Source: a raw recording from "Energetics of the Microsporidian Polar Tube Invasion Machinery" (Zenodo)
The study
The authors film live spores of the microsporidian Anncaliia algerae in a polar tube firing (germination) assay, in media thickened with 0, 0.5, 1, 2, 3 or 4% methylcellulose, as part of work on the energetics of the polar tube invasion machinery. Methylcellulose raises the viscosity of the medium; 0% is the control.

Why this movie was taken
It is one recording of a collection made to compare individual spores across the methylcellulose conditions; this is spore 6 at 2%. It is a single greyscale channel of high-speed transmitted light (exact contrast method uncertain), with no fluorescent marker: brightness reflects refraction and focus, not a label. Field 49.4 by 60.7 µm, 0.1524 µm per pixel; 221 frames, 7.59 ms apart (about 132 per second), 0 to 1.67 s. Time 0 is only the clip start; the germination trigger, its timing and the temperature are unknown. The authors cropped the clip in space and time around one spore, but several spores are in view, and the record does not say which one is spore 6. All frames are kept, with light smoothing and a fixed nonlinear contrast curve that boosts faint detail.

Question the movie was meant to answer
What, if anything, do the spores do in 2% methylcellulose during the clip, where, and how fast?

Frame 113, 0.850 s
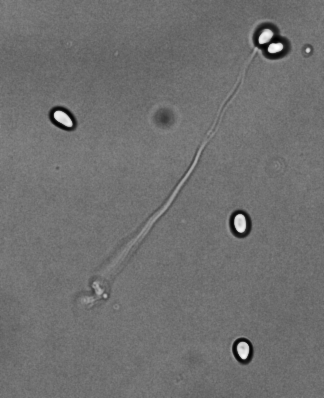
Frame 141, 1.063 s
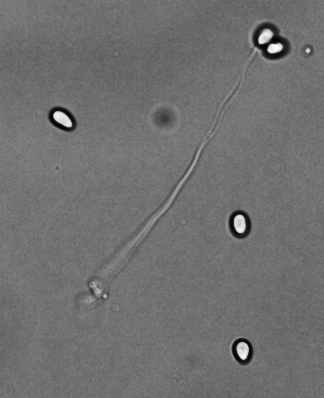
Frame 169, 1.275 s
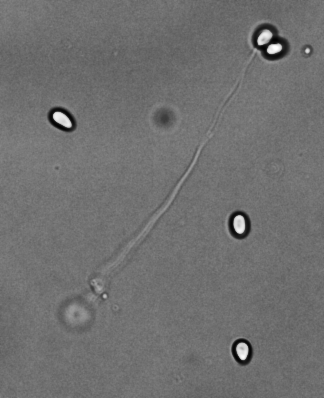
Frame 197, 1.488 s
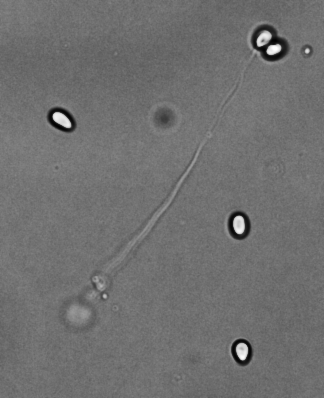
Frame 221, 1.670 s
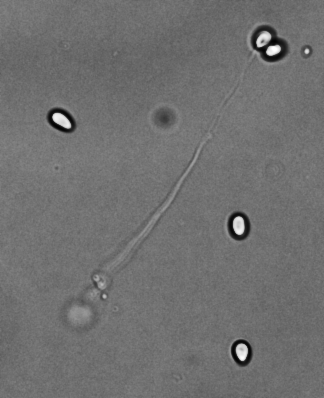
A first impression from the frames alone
Shaft loses contrast from the spore outward at about 700-800 µm/s, faster than the tube tip ever advanced. By the notes' measurements, the shaft keeps its contrast through the quiet phase. It then loses about a third, first at 10-20 µm and about 20 ms later at 27-35 µm. Those midpoints give a front of roughly 700-800 µm/s (a few frames only, so rough), about twice the peak tip speed. The rounded body is already outside at 1.237 s, while the far shaft is still high-contrast. If the front is the rear of the cargo, the sporoplasm was a continuous column tens of µm long, leaving at its front while its rear was still in the shaft. An alternative is that the lost contrast is an inner, not yet everted tube layer, so the front would mark the end of eversion rather than cargo transit.

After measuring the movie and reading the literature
Fired parasite tube fades as contents emerge
In all three recordings where the parasite's contents clearly popped out of the far end of its fired tube, the tube faded within a few hundredths of a second; in only one of the three did the fading clearly sweep from the spore outwards along most of the measured tube.

What could not be tested comes first. Nothing is labelled, the tube is too thin to measure its width, and only three ejections were available. The cause of the fading is therefore inferred.

A microsporidian spore fires a long thin tube and, after a pause, its contents appear as a round body at the far end. The first reader noticed that the tube fades at that moment, apparently from the spore outwards.

The fading is real. The shaft loses about a third of its contrast at 18-32 µm, centred on frames 165-167, and does not regain it. Unfired spores barely change (about 1%), and a blob and bead change 2-3%. The body has about half its final area at frame 163, when the outer shaft keeps 86% of its removable contrast. Material was already outside while the outer tube still looked full.

The travelling front is not established in this movie. Between 14 and 30 µm three measures give 670-1040 µm/s, against a tip maximum near 340 µm/s. Nearer the spore and beyond 32 µm the trend reverses, and over 17-33 µm simultaneous loss fits equally well. Lags are about two frames.

The other movies help in part. Both opened movies with a clear ejection show stronger fading, so the count is three of three; three tubes without a clear ejected body show no sudden drop, by a coarser measure that I did not run on the positives. Methylcellulose is not required, since one fading tube was in plain medium. A clear outward front appears in one of three: the 2% spore 3, at about 1,000-1,600 µm/s, although its outermost point fades early. The 0% spore 8 is partial: a two-step fit over its near half gives about 900 µm/s, but a simple half-loss slope there is zero and several stretches fade out of order. Its later near-simultaneous drop coincides with a jump in body size, in that movie only.

The most economical reading is that contents fill the tube and then leave it. Narrowing as pressure falls is a serious rival or partner. An inner layer finishing eversion is less likely but not excluded, since the far end of the main tube keeps changing shape for a long time.

The source describes abrupt late expulsion of nuclei. The nearest paper, Jaroenlak 2020, describes the three phases, nuclear speeds and waveform loss at cargo emergence. Cryo-ET of another species shows wide full and narrow empty tubes. What remains is a label-free timing of the emptying and one measured outward lag; Frixione 1992 could not be read and figures were unavailable. Faster imaging with labelled cargo and tube wall would decide it.

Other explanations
1. Tube narrowing or pressure relaxation as the main cause, about 25%, and probably a contributor. For: near-simultaneous parts of the loss; empty tubes narrower in cryo-ET. Against: the outward lag in 2% spore 3. Cannot be separated from cargo loss here.
2. End of eversion, an inner layer running out, about 10%. For: outward direction would fit; the main tube's far end keeps changing shape until about frame 150. Against: straight extension in the main movie passed 41 µm at about frame 43, some 120 frames earlier; loss accompanies body release. Not directly excluded.
3. Tube straightening, tilting or moving out of focus, about 3%. For: tubes shift and straighten at ejection. Against: the contrast measure tolerates lateral shifts and the loss persists.
4. Global focus, light, drift or processing, under 1%: static objects nearly unchanged.
Separately, for the main movie alone, simultaneous rather than travelling loss is not excluded.

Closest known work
Nearest: PMC7526891 (opened). Same species; cargo appears at the tip after a 790±360 ms static phase, the tube's waveform shrinks as cargo emerges, nuclei pause and move at 270±115 µm/s, and incomplete firings lack cargo. Left as new in what I read: sudden shaft contrast loss timed against body emergence, and in one spore a measured outward lag.
PMC10931468 (opened): Vairimorpha necatrix cryo-ET, full tubes over 120 nm and thin-walled, empty ones narrower and thick-walled. Predicts fading, but snapshots without direction or speed.
PMC10942582 (opened): source, two-stage expulsion.
PMC10865828, PMC7021473, PMC10381864: openings only, not opened. Frixione et al. 1992 (ref 24 of PMC7526891) was not available and could already describe this.

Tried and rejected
Single front along the whole main-movie shaft: rejected. Two-step model in the main movie: over 17-33 µm it is slightly preferred (BIC -1169 vs -1162) but puts the common drop before the front and its slope interval spans zero; over 7-33 µm it is worse than simultaneous (-1624 vs -1634); not counted as support. Template projection: mixes in slow shape change. 25% threshold times: unstable in the main movie, near-flat in 2% spore 3 (3545 µm/s at 9-32 µm), slightly reversed in 0% spore 8 at 5-24 µm. One-line fit in 0% spore 8: not informative. Spore dark-pixel count falls slowly from about frame 168 and an inner dark spot grows later; not used as proof. Cargo volume: not attempted, body defocused.
Processing check: the fixed contrast curve is monotonic, so it can distort percentages but not create a timed drop; smoothing is spatial only. My own smoothing along the tube (about 0.8 µm) and window averages (about 2 µm) blur position, not time. Cropping hides anything outside view. The 7.59 ms frame interval leaves lags of only two to five frames, the main limit on every speed.

